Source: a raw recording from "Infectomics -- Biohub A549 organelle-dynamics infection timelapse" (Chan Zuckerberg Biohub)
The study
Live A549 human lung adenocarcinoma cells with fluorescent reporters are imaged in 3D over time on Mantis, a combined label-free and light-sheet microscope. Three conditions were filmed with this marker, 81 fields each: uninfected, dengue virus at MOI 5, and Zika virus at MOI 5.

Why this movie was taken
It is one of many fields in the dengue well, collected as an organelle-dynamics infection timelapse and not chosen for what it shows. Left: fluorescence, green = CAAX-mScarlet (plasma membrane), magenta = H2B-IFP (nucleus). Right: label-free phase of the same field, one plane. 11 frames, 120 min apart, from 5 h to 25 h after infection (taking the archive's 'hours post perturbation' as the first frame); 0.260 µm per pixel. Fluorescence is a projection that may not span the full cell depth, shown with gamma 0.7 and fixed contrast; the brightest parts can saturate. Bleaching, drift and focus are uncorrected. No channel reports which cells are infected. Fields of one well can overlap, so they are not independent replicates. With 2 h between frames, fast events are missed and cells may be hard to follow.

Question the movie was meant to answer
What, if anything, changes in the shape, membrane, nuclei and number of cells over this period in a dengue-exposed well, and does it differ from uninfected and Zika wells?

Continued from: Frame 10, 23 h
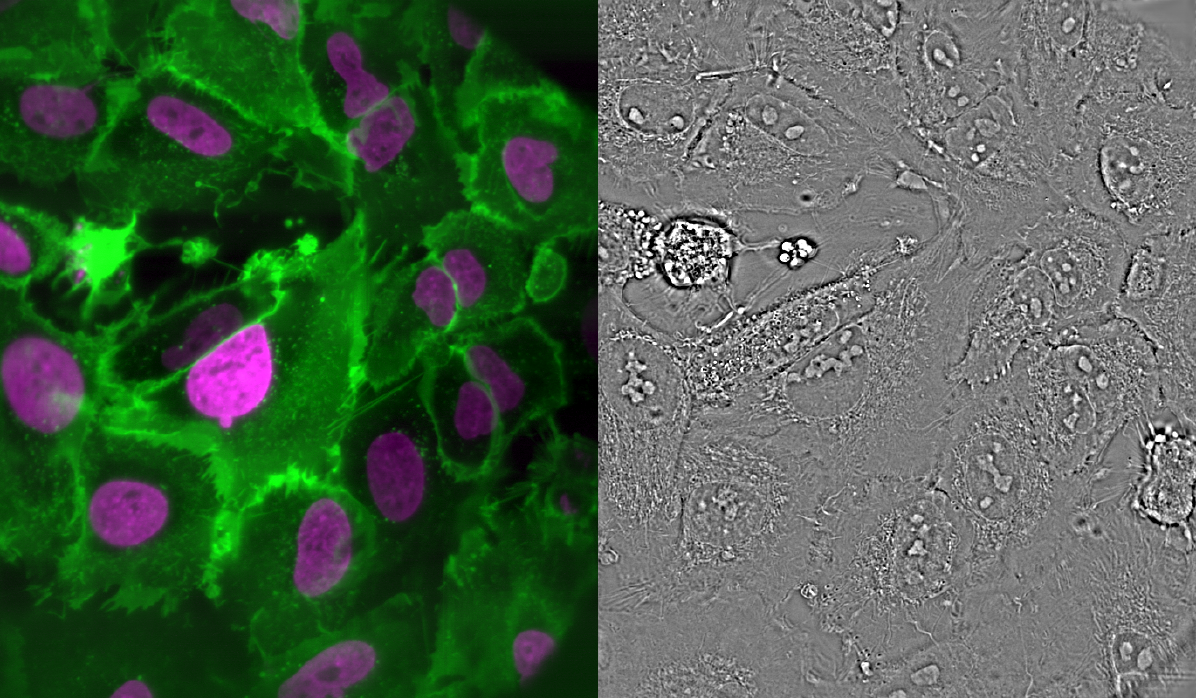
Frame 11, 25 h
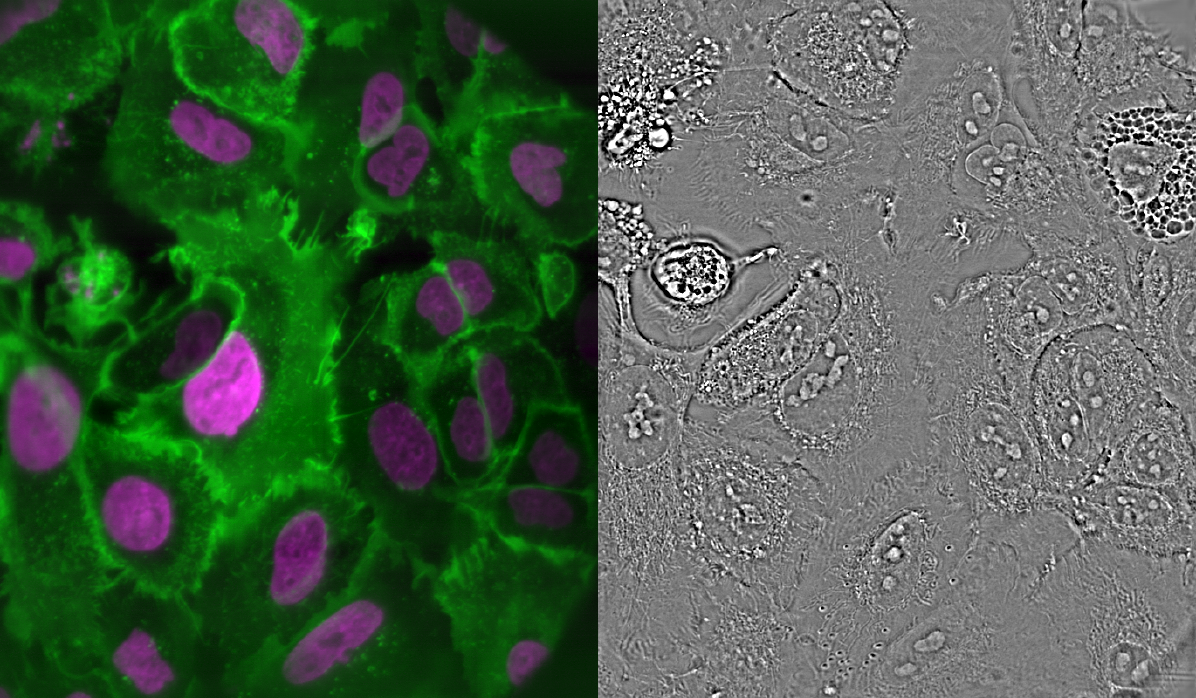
One cell near the upper-right border has filled with large vacuoles within two hours, packing a honeycomb around its still-intact nucleus, whose notch was there before the vacuoles. CAAX does not outline them, so they may be swollen ER or another internal compartment rather than plasma-membrane blebs. Zika is known to cause ER-derived vacuolation in other cells (PMC6971992), and a dengue effect is possible here, but stress or ion imbalance could do the same.

A second cell, in the upper left, has probably died by apoptosis: its smooth oval nucleus has become scattered H2B fragments within a bubbling mass. The former binucleate cell has rounded into a vesicle-filled body with chromatin pieces inside, supporting its death.

The dividing cell at the far border has finished: two flat cells with matched nuclei and a membrane between them now occupy its site. The brightest-nucleus cell has spread its lamella into the gap. Division and spreading thus continue beside late damage. Similar honeycombed cells appear by 23–25 h in another dengue field but not in three uninfected fields, yet without an infection marker the link stays unproven.

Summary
A549 cells hold a loose sheet by adhesion, crawl by actin-driven protrusion and actomyosin contraction, and renew the sheet by division, while dengue, where present, would replicate on ER that neither label marks. From 5 to 15 h, cells migrated, one by 20–35 µm every two hours, stretched tethers and spread lamellae over most of a bare gap; one cell was already apoptotic at 5 h. Probable sisters appeared at 11 h, apparently joined by chromatin from 13 h. By 15–17 h the link had thinned almost to background while their nuclei moved over 40 µm apart, then the nuclei drew back together, and by 21 h they shared one outline, probably after failed abscission. Division continued late: a granular, prophase-like nucleus at 17 h gave way to a pair at 19 h, and three more cells divided between 19 and 25 h. Damage came late. The binucleate cell had collapsed by 23 h, and by 25 h a second cell had fragmented chromatin and a third was filled with vacuoles. Most remaining cells were still spread, with smooth nuclei and spiky, CAAX-rich edges.

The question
The movie answers partly: it describes changes but cannot assign them to dengue. Shape and membrane outline changed mainly through migration and spreading (5–15 h). Most nuclei stayed intact, except the bridged pair (13–21 h) and the fragmented ones (23–25 h). Intact nuclei in view rose from about 19 at 5 h to about 24 at 25 h, so division and arrivals outweighed loss, although cells crossing the border make this a poor measure of growth. A limited comparison is possible. At 25 h, strongly contrasted phase texture, mostly vacuoles and blebbed dead bodies, covered 11% of this field and 15% of another dengue field, 9% of one Zika field and about 2% of each of three uninfected fields, which showed divisions but no honeycombed cell. The Zika field showed blebbed bodies without a comparable honeycomb. Late damage thus differs from the uninfected fields examined, but so few fields, one well per condition and no infection marker leave the cause open; mitotic error or stress could explain single cells. Migration, spreading and division also occurred in the uninfected fields.

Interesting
1. A probable chromatin bridge preceded apparent binucleation and death (13–25 h). Unresolved bridges can end in cytokinesis failure (PMC8160109), and p53-dependent apoptosis could follow. I am fairly sure of the sequence, but not of the cause, nor that the thread was continuous at 15 h. Faster 3D imaging with midbody and lamin reporters, caspase and p53 readouts, and bridge frequency in uninfected wells would test it.

2. One cell became a honeycomb of vacuoles around an intact nucleus by 25 h. In another dengue field several cells did so at 23–25 h, and one seemed to have lost its vacuoles two hours later, so the state may be reversible. The vacuolation is clear; its origin is not. Swollen ER, macropinosomes or endolysosomes are possible, the missing CAAX outline offering only slight support for ER. Dengue triggers ER stress signalling in A549 by 24 h (PMC2045667), which fits the timing. ER and endolysosomal markers, dextran uptake and viral NS3 or dsRNA staining would separate these.

3. Late damage clusters in the upper left at 25 h: the fragmented cell and the dead binucleate cell flank a border cell with coarse vesicles beside its compact H2B. This could be local viral spread, a response to dying neighbours, or chance; my confidence is low. Mapping deaths against viral antigen across all fields, with a replication inhibitor and uninfected controls, would test it.

